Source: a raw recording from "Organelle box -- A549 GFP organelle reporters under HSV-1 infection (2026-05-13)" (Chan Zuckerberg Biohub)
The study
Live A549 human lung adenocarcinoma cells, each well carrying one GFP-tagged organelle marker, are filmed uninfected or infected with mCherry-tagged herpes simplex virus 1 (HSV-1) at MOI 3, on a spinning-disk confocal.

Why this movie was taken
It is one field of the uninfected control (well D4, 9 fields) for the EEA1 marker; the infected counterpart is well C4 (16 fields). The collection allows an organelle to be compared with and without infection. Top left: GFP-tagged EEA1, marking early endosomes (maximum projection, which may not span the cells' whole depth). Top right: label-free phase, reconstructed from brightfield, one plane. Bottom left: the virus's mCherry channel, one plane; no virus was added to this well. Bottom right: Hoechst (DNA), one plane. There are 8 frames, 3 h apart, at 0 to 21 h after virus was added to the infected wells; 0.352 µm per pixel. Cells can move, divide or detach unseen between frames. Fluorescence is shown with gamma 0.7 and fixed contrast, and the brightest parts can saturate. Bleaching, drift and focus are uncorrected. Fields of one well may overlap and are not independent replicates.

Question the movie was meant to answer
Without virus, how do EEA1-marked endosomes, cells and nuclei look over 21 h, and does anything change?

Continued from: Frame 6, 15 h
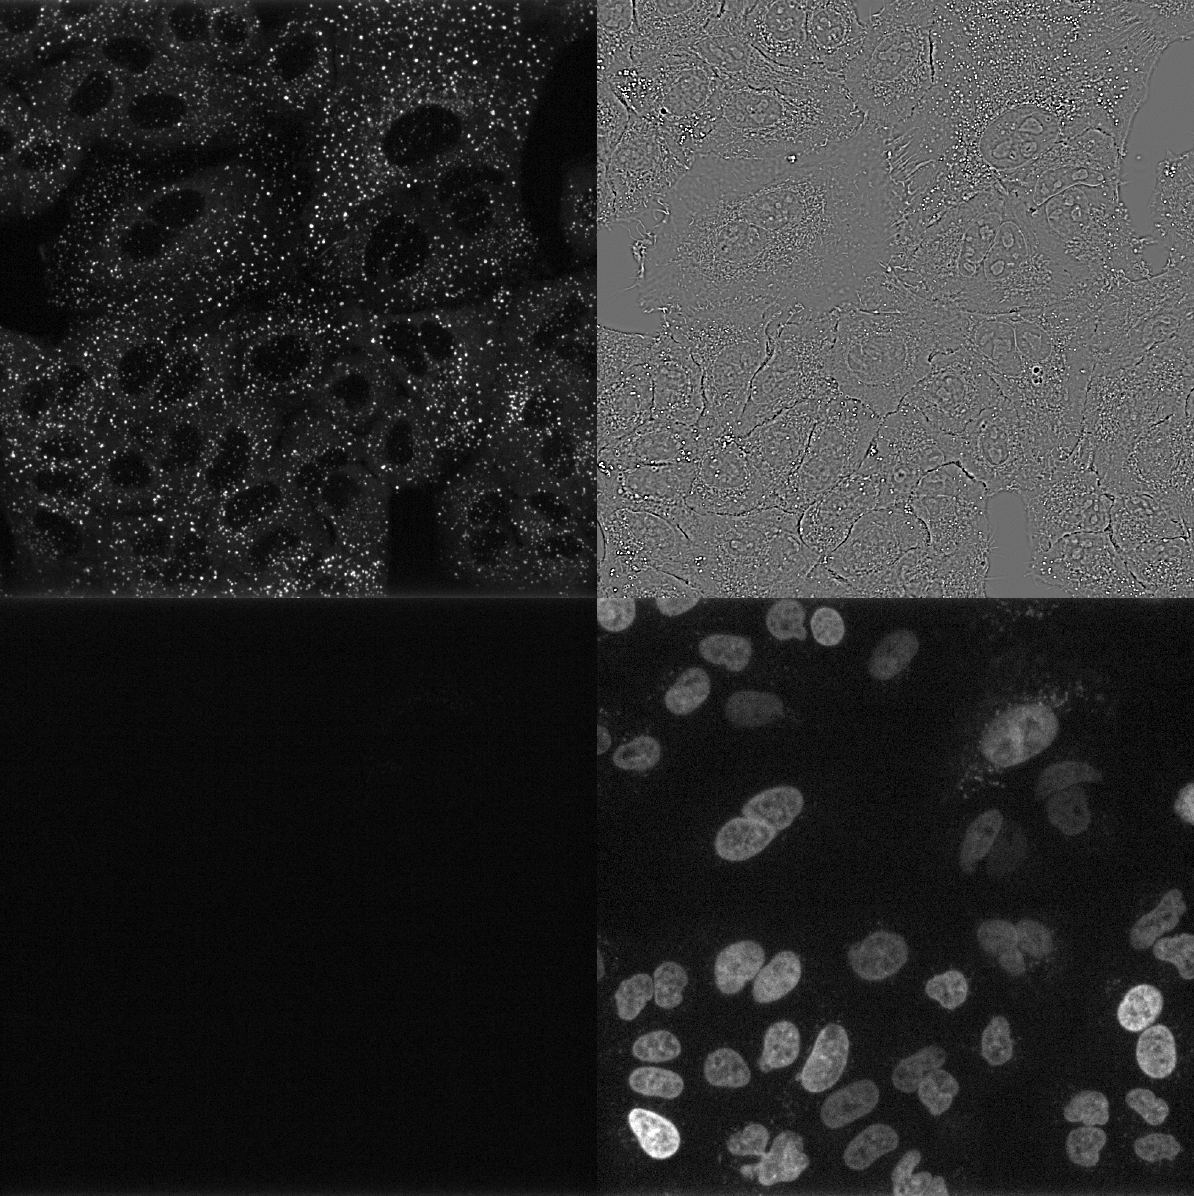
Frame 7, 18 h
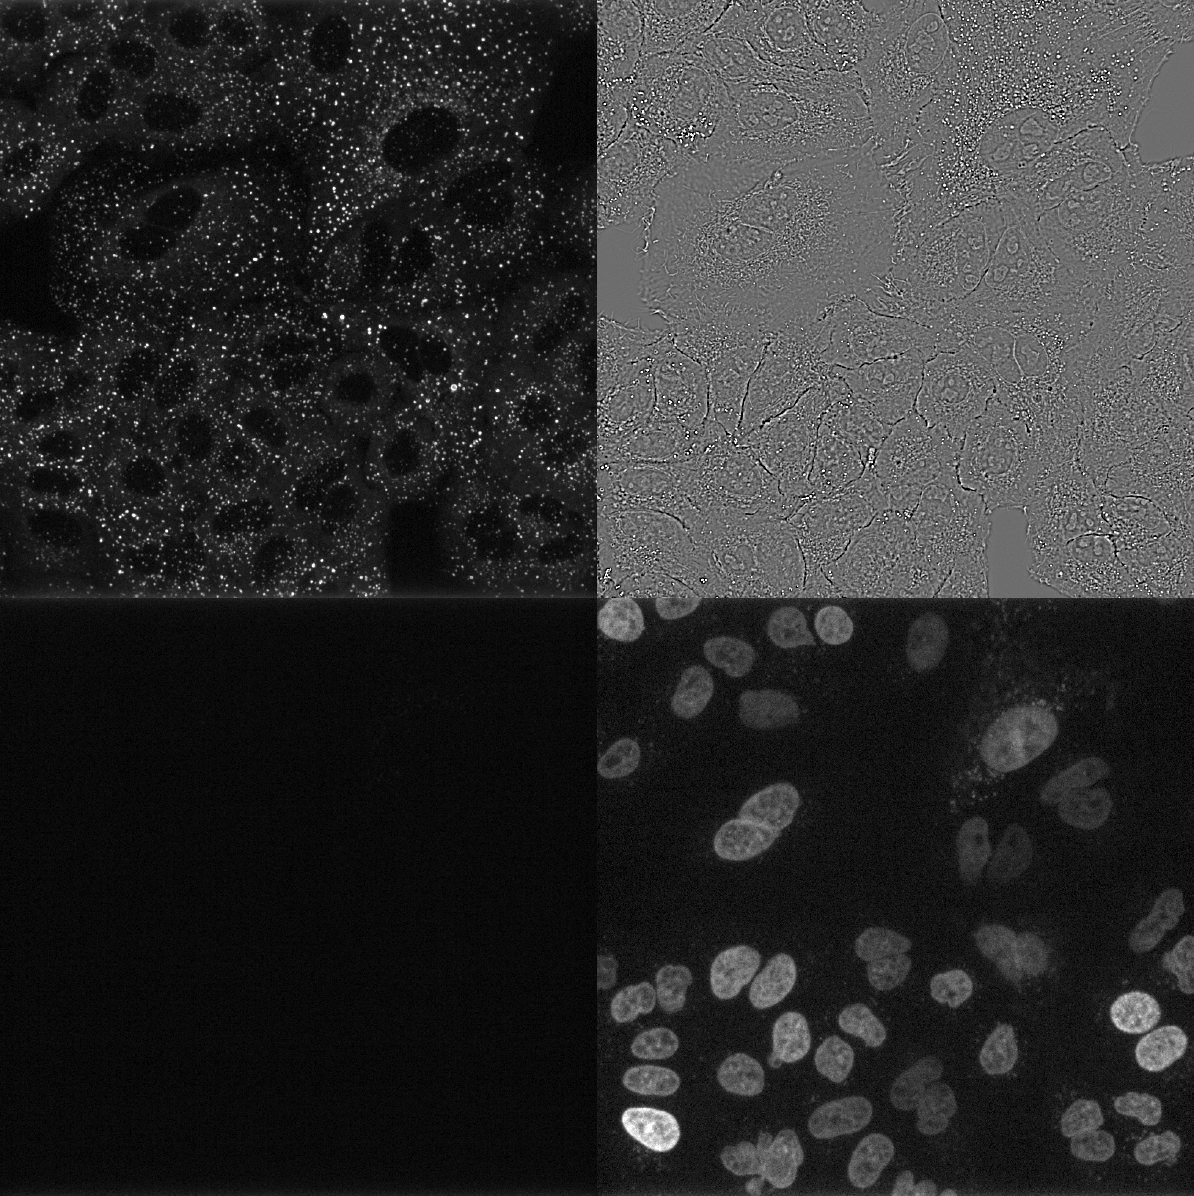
The culture has resumed dividing: in the lower island, two large interphase nuclei have each been replaced by a smaller pair, so both cells probably passed through mitosis unseen between frames. All four nuclei already have interphase texture, exclude EEA1 and sit among dispersed puncta, so endosomes again reached both sides without collapsing.

Below the very large upper cell, one dim nuclear pair has drawn apart, with EEA1 puncta between the nuclei and an apparent cell border there. This strengthens the reading that their parent divided by 6 h and that cytokinesis was completed; the other dim pair stays closely apposed, so it may instead share one cell.

Cells at the right have spread across much of the gap beside the upper cell, continuing sheet closure. In that upper cell, EEA1 puncta are about twice as dense within 8 µm of the nucleus as 16 to 26 µm away. The gradient was already present at 0 h, at about 1.4 to 1.5 times, and has steepened gradually. Hoechst specks are more numerous, perhaps reflecting build-up of vesicles, and faint mCherry-channel specks persist around the nucleus. Elsewhere endosomes remain small and scattered, and the mCherry channel is essentially empty.

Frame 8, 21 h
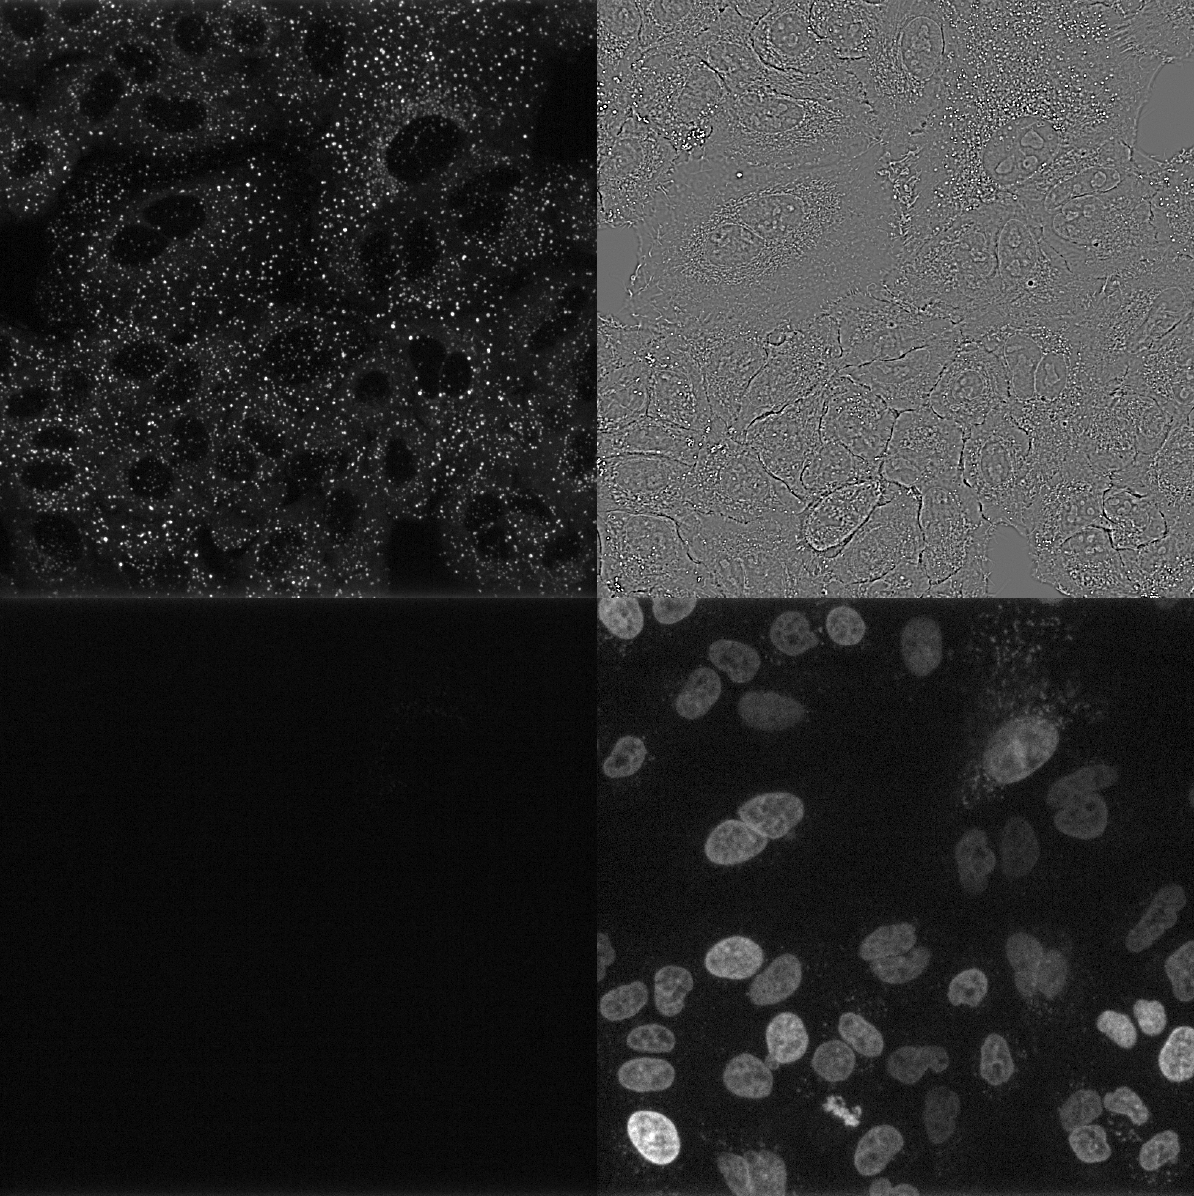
The control culture is still proliferating at the last frame. In the lower island, a cell with a large interphase nucleus at 18 h has rounded up, and its chromosomes have condensed into a ragged, plate-like figure, probably prometaphase or metaphase. Its EEA1 haze shows no clear nuclear void, as expected once the envelope opens. Near the right edge, one of two bright nuclei has become a smaller pair, so that cell probably divided unseen while its neighbour stayed in interphase.

The very large upper cell has its most Hoechst specks yet, now spread far through its cytoplasm, and the faint mCherry-channel specks seen around its nucleus in earlier frames remain. Sparser Hoechst specks have also increased in other cells. With no virus added, this favours autofluorescent or dye-loaded granules, perhaps lysosomes or lipofuscin, over mitochondrial DNA. The upper cell's perinuclear EEA1 crowding persists.

Elsewhere endosomes remain small and scattered. Over 21 h, uninfected cells divided and spread while EEA1 puncta stayed at about 90 per 1000 µm² of cell area, without lasting culture-wide clustering or swelling. That is the baseline against which infection can be judged.

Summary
EEA1 is recruited to early endosomes by Rab5 and PI3P and tethers vesicles for fusion, so the GFP puncta mark compartments that receive and sort endocytosed cargo. The haze between them is the cytosolic pool. At 0 h these A549 cells held many small, separate endosomes in loose islands containing some very large cells. One cell was in early mitosis; by 3 h two interphase daughters had replaced it, both with puncta, and another cell in the lower island had divided. Further probable divisions followed by 6 and 9 h, including those of two large cells whose four nuclei stayed separately outlined afterwards. A mitotic cell at 9 h gave way to two nuclei by 12 h, a rounded cell at the lower edge had respread by 15 h, and further nuclear pairs appeared by 18 h. Another cell was in mitosis at 21 h. Endosomes stayed discrete in dividing cells and reached both daughters, as a dispersed organelle allows. Cells spread until the share of the field they covered rose from about 82% to 97%. The very large upper cell accumulated Hoechst-positive specks, and its endosomes became gradually more crowded beside the nucleus.

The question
Largely answered for this field. Without virus, EEA1 endosomes remain small, numerous and scattered from 0 to 21 h: about 89 to 94 puncta per 1000 µm² of cell area at every time point, with no change in typical spot size. Mean marker signal in cells fell by about 17%, which bleaching or cell thinning could explain. A second field of the same well behaved alike. What changes is the culture: nuclei become more numerous (roughly 34 to 51, approximate because touching nuclei are hard to separate) and the sheet closes, best seen by comparing 0, 12 and 21 h; condensed mitotic figures appear at 0, 9 and 21 h. The exception is the large upper cell, where a perinuclear EEA1 gradient present from 0 h steepened from about 1.4 to 2-fold. Frames 3 h apart in a maximum projection leave endosome dynamics and small shape changes unresolved. In one infected field of well C4 the same count fell from about 84 to 29 per 1000 µm², although the marker also dimmed and cells shrank there; more fields are needed to judge infection.

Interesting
1. The very large upper cell showed Hoechst specks beside its nucleus from 3 h (a few at 0 h), lost from view at the blurred 6 h frame and widespread by 21 h, with faint matching mCherry-channel signal clearest from 12 h. Sparser specks increased in other cells and in another control field. Hoechst has protonatable basic nitrogens (PMC7674423), so trapping in lysosomes is plausible; lipofuscin is another possibility, and senescence of this cell is only a guess. The accumulation is fairly clear, its identity uncertain. Test with LysoTracker, unstained controls and senescence-associated β-galactosidase; such specks could mimic weak viral signal.

2. The large binucleate cell kept two apposed nuclei whose combined area rose from about 430 to 560 µm², without visible division. It may have failed cytokinesis earlier and be arrested, or be growing through a long cycle. At 12 h it also had a ruffling process and a vacuole about 6 µm across, probably a macropinosome, gone by 15 h. Persistence is clear, arrest speculative. Test with longer filming, FUCCI, p53/p21 staining and dextran uptake.

3. One very bright nucleus in the lower-left island stayed single and bright throughout while neighbours divided. It may have high DNA content or a G2 delay, possibly worsened by Hoechst and light; better focus or dye uptake could also explain it, and its signal partly saturates. Confidence is low. Test by integrated DNA content, EdU and cyclin B1, and by varying dye and light dose.

